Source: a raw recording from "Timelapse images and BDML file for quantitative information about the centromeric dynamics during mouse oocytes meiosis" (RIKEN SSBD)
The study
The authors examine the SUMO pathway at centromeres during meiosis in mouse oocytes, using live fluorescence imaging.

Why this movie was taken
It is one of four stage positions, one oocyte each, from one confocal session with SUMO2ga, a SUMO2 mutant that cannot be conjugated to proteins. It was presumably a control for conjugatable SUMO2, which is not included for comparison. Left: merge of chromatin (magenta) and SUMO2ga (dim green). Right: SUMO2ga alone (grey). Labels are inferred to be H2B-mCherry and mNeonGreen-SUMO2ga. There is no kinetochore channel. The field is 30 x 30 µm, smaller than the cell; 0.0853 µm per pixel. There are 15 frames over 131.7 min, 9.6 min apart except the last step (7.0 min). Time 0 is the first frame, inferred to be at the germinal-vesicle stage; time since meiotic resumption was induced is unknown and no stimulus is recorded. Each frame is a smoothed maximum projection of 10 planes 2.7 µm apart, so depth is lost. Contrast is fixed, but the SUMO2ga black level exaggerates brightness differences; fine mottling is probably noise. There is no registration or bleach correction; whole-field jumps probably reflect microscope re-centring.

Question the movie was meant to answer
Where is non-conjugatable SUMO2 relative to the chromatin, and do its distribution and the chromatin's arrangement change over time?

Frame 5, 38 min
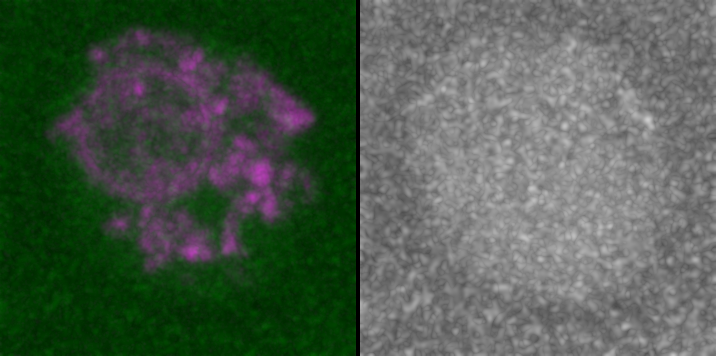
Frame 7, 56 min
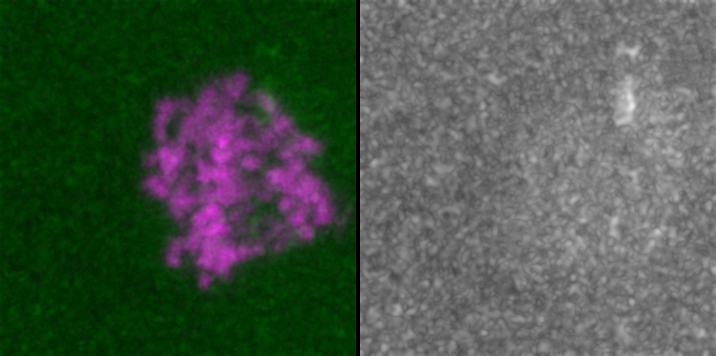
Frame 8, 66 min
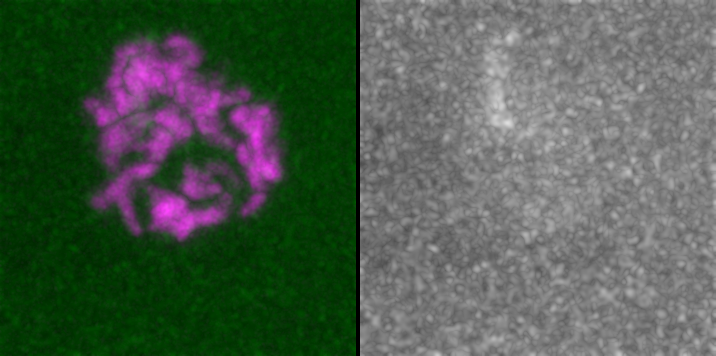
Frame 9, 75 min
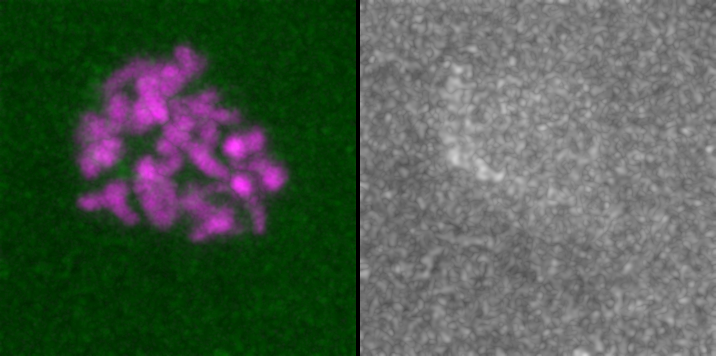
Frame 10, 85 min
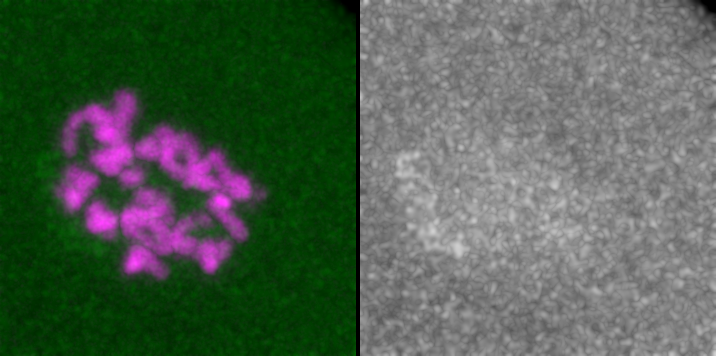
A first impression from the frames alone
Non-conjugatable SUMO2 is retained, and apparently intensified, in a border streak as the soluble nuclear pool disperses. Seen: a faint patch or short streak at the nuclear edge before breakdown becomes the brightest SUMO2ga structure at 56 min, in the same interval in which the nuclear excess falls by about half. It remains at 66 and 75 min. It does not follow chromosome shapes, and its upper piece at 56 min lies outside the chromatin. Established: SUMO2ga cannot be covalently attached through its C-terminus. Inference: SUMO2ga is held non-covalently, for example by SIM-containing proteins on a microtubule-organising centre or on nuclear pore or lamina remnants, and some may be newly recruited at breakdown. This matters because SUMO2ga is presumably the negative control. An aggregate, or better focus at 56 min, could mimic it.

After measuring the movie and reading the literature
SUMO2 mutant marks a likely spindle-organising structure
In four of four mouse egg cells filmed, a SUMO2 protein that cannot be attached to other proteins forms a small patch beside the chromosomes around the time the nucleus breaks down; in three it was already at the nuclear edge beforehand and in two it later spread or split, as spindle-organising centres are known to do, but no marker was imaged to prove what it is.

Mouse oocytes have no centrioles. They build the meiotic spindle from acentriolar microtubule-organising centres (aMTOCs), which stretch along the nuclear envelope and fragment around breakdown (PMC4501430). The decisive tests of this finding cannot be run here: there is no organelle marker, free fluorophore, SIM-binding-dead mutant or raw z-stack. What the patch is, and why SUMO2ga is there, is therefore inference.

Seen. In the main movie a patch at the nuclear border measures 49-100 units in frames 1-5 and 161-230 in frames 7-11. Searching each whole frame without choosing a place, it is the largest blob in 12 of 12 frames (1-12), and in 24 of 25 called frames over four oocytes. It is not chromatin bleed-through: pieces lie outside the chromatin with no red excess. It outlasts the reader's last frame, as a beaded arc to about 100 min. A patch appears around breakdown in 4 of 4 oocytes, on the nuclear border beforehand in 3 of 4, and spreads or splits in 2 of 4.

Against. Several weak frames (main 3 and 6; L2 2 and 7; L4 7 and 9) are no brighter than the largest random blob in the top 5% of control frames. L4 shows nothing in frames 1-5, and L1 nothing before breakdown, though its field drifts. Brightening at breakdown occurs in 1 of 3 testable oocytes; the largest piece in L2 and L4 does not brighten. 'The nuclear pool halves' is true only against an unusually bright frame 6.

Processing. Maximum projection of ten planes 2.7 um apart could not create a recurring patch, but can change its apparent brightness and its overlap with chromatin. Simulated masking would leave the strong streak at 226-299 on the edge site, but 89-192 over the nucleus, against 49-100 observed. So masking alone is unlikely in the main movie; uneven plane sampling is not excluded.

Inferred. An aMTOC is the best identity (about 65%), ahead of an inert aggregate (15%) or envelope remnant (14%). SIM binding, generic partitioning and misfolded protein are not separated.

Novelty. The nearest opened paper, PMC4501430, shows the same behaviour for Cep192. SENP3 at gamma-tubulin (PMC4616058) links the SUMO machinery to these structures. Non-conjugatable SUMO2 there was not found in print, but the source paper and a 2010 mouse-oocyte SUMO study could not be read.

Deciding test: SUMO2ga, SIM-binding-dead SUMO2ga and free mNeonGreen, each with Cep192, in fine z-stacks through breakdown.

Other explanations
1. Nuclear pore, lamina or membrane remnant or invagination (about 14%). For: border location; seen best around breakdown. Against: one focal site, no rim label; spreads for tens of minutes after breakdown in the main movie.
2. Inert aggregate, autofluorescent body or overexpression artefact (about 15%). For: dim, no control, absent early in L4. Against: similar stage and place in 4/4; changes shape in 2/4. An aggregate collected at an aMTOC is not excluded.
3. For the brightening only: better sampling of a thin structure by planes 2.7 um apart, or loss of nuclear masking (about 60%). For: no brightening per piece in L2 or L4; frame 6 shows a jump in brightness and field. Against: five weak then five strong main frames; edge-site masking simulation.
4. Noise: about 1% for the main structure and L2; individual weak frames could be noise.
5. H2B bleed-through or chromatin label (<3%): pieces outside chromatin without red. Some pieces overlap chromatin in projection at frames 8-9.

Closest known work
Nearest: PMC4501430 (opened passages): EGFP-Cep192 MTOCs stretch along the nuclear envelope and fragment before and after breakdown in mouse oocytes. Same place, stage and shape change; different protein, no SUMO in the passages read. Left as new: a non-conjugatable SUMO2 signal with that behaviour, if it is an MTOC.
PMC4616058 (opened passages): SENP3, a SUMO protease, is closely associated with gamma-tubulin in mouse oocytes and needed for normal poles; says SUMO-1 is on the spindle and SUMO-2/3 more at centromeres. No free SUMO2 on MTOCs.
PMC11496499 (opened passages): SUMO-2/3 nuclear at GV, on chromatin after breakdown; no MTOC pool mentioned.
PMC12077520 (opened by keyword, no match): its abstract reports SIM-independent SUMO binders.
PMC12751080 (opened by keyword, no match): review of non-covalent SUMO binding.
PMC3322456 (tried, not in the open collection): SUMO pathway in mouse oocyte maturation; may contain relevant localisation.

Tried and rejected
A single lucky focus at frame 7 as source of the streak: rejected, present in neighbouring frames and around breakdown in 4/4 oocytes. Noise: rejected for the structure, not for each weak frame. Bleed-through: rejected. Masking as the whole cause of brightening: not rejected; argued against at the edge site only. General brightening at breakdown: dropped, 1 of 3 testable oocytes. 'Nuclear pool halves': holds only against frame 6. Other blobs as bright as weak frames exist in L4 frames 11-15 and L1 frames 13-14; those in L1 frames 13-14 lie near the dark cell edge, the L4 ones are unexplained. A check returned no output and was replaced by a check.

